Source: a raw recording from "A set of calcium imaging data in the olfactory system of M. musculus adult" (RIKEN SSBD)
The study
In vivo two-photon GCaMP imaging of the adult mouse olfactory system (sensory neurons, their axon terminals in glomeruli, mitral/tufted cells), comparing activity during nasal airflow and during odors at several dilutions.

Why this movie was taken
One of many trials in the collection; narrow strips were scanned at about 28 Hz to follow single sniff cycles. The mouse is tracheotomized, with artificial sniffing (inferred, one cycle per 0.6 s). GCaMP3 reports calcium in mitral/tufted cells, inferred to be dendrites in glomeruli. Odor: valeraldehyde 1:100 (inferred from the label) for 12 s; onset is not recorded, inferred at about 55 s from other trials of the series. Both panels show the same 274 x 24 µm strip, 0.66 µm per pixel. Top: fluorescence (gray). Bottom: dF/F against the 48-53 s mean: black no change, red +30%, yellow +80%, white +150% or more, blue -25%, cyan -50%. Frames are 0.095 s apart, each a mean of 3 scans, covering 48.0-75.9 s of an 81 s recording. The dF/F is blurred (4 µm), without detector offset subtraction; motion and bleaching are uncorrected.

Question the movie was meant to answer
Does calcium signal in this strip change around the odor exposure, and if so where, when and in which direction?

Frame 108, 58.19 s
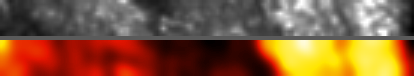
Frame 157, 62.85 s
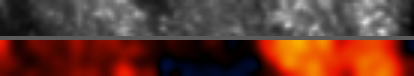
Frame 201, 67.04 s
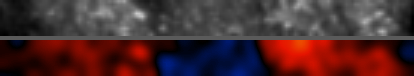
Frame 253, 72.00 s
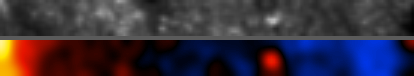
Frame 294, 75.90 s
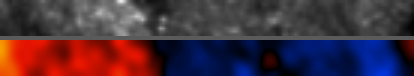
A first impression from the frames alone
After odor, neighbouring regions seesaw almost in antiphase within each sniff. Seen: when gap-side tufts are high (71.04, 74.28, 75.90 s) the middle region is below its mean; when gap-side tufts are low (70.28, 75.04 s) the middle region returns to about baseline. Before odor both rose and fell together (48.38, 48.76, 53.14 s). The notes measure a lead of about 0.24 s for the middle region, in a 0.61 s cycle, repeated across four trials. Inference: the airflow rhythm has not merely changed size; its phase has been reassigned for seconds after odor. This could be reciprocal lateral inhibition across the gap, loss of the early or late part of airflow input, or different forces (inhalation versus exhalation) driving each glomerulus. A uniform focus shift would not give opposite signs.

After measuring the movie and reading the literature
One patch keeps its odor timing after odor
In four of four trials in one mouse, one patch of olfactory bulb kept peaking about a quarter second late in each artificial sniff for at least 8 seconds after an odor, while its neighbour went back to its earlier timing, so the two only look as if they seesaw.

The tests that would fix the cause could not be run: there are no air-only trials, airflow or odor traces, terminal images or drug trials for this field. What follows is a description from 4 of 4 trials, one mouse, one odor.

The observation holds. Before odor the middle lags the gap-side by about 0.02 s in a 0.60 s cycle and traces correlate at +0.80 to +0.88; after odor the middle leads by 0.22-0.24 s and correlations are -0.38 to -0.73, in 4 of 4. The cited frames check out. At 130-140 degrees it is near antiphase.

The interpretation needs narrowing. On a clock extrapolated from the pre-odor rhythm, 80 of 80 column-trials left of the gap end more than 0.15 s late, and 59 of 59 in the middle stay within 0.06 s. Uncertainty in that clock allows a middle shift of -0.11 to +0.09 s. Measured against rB, without extrapolation, gap-side goes from 0.00-0.02 to 0.23-0.25 s late and the middle returns to within about 0.04 s of its former value; rB is weak after odor.

The split is not created at offset. Gap-side delay grows from odor onset to +0.20 s and stays, moving a further 0.02-0.04 s; the middle is delayed by odor too and then reverts. One patch keeps its odor timing, its neighbour does not.

Averaging did not make it: synthetic signals averaged and sampled like the movie return a known 0.24 s shift as 0.241 s and zero as zero. Motion regression moves phase by at most 0.007 s. Delays step sharply at the gap, where modulation is smallest. The raw 28 Hz scans were not seen.

Evidence on mechanism is mixed. Reciprocal inhibition is not needed for the phase: the middle keeps its own phase and cycle amplitudes do not trade off. But cycle levels are weakly anticorrelated (mean r -0.34, p 0.03), which speaks for some coupling. Residual or slow odor drive fits the large late-phase surge at the left edge and the raised gap-side level. Simple washout is contradicted, because gap-side level rises after odor in 4 of 4. I put odor drive at about 50% and a circuit trace at about 25%.

The presumed source, Iwata et al. 2017, was not accessible. The nearest paper opened, PMC12506969, says it reports odor-caused phase shifts on an airflow rhythm; persistent firing after odor is also known. What I did not find is the phase being kept after odor by one patch and lost by its neighbour, in a limited search. It is a robust new case of a known kind, in one field.

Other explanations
1. Reciprocal lateral inhibition across the gap, about 12%. For: middle level and amplitude reduced; cycle levels of the two sides correlate negatively on average (mean r -0.34, permutation p 0.03; trials 2-5: 0.00, -0.19, -0.81, -0.38); a small negative gap-side component in the middle in 3 of 4 trials (-0.07 to -0.14). Against: middle phase equals its pre-odor phase; cycle amplitudes do not trade off (mean r +0.04, p 0.81). Slow tonic inhibition is not excluded.
2. Circuit or cellular persistence without odor (afterimage, neuromodulation), about 25%. For: stable for about 8 s, rising rather than washing out. No direct test; terminals not imaged.
3. Offset-triggered rebound, about 10%. For: levels rise after offset; left-edge phase jumps from about -0.13 to +0.25 s. Against: gap-side was already late during odor.
4. Loss of the early part of airflow input in the middle, under 3%. Against: folded waveform keeps its peak and trough times.
5. GCaMP3 kinetics or level-dependent filtering, under 5%. Against: right-hand regions reached about 2-2.5 times baseline without a late shift.
6. Motion, spill, dF/F scaling, averaging, under 3%.
7. Airflow itself changed, under 3%: middle and weak rB keep their mutual timing while gap-side moves.

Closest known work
Nearest paper opened: PMC12506969 (passages), which summarises Iwata et al. 2017 (not opened): odor shifts the phase of an airflow rhythm in mitral/tufted cells. Same kind of effect, probably same data. Left as new: after odor, one patch holds the shifted phase for at least 8 s while its neighbour reverts.
PMC7378796 (passages): sniff-locking and mitral-cell phase advance in odor responses; no post-odor phase in passages read.
PMC7485133 (passages): review; persistent discharge after odor. Same: activity outlasts odor. Differs: no phase split.
PMC4672005 (passages): methods for latency change with concentration and adaptation; no post-odor phase in passages read.
PMC3610170 (passages): offset responses in awake mice can follow sniff bursts; here rhythm rate is constant.
PMC9352350 (passages): Methods mention odorant adsorption and inter-trial contamination; no phase result in passages read.
PMC6397952 (keyword query only, no match; abstract seen): ON/OFF-like concentration-change responses in mitral/tufted cells.
PMC8059884 (abstract only), PMC6597857 (abstract and an unmatched query): inhalation-linked timing diversity.

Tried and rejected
Seesaw as reciprocal coupling: amplitudes do not trade off, but cycle levels are weakly anticorrelated (p 0.03), so it is disfavoured, not excluded. Motion, spill, saturation, duplicate frames: rejected. Clock error: cannot create the relative delay; widens the absolute middle shift to -0.11 to +0.09 s. Three-scan averaging and 0.095 s sampling: simulated with a known shift, 0.24 s came back as 0.241 +/- 0.008 s and zero as 0.000 s. Simple odor washout: contradicted by rising gap-side level in 4 of 4. My first report said all regions shared one pre-odor phase and the right side stayed at air phase: too wide, since rA is weak and offset by up to about 0.14 s, and rB advances up to about 0.13 s at odor onset. Searches for a post-odor phase split found none, in open titles and abstracts only.

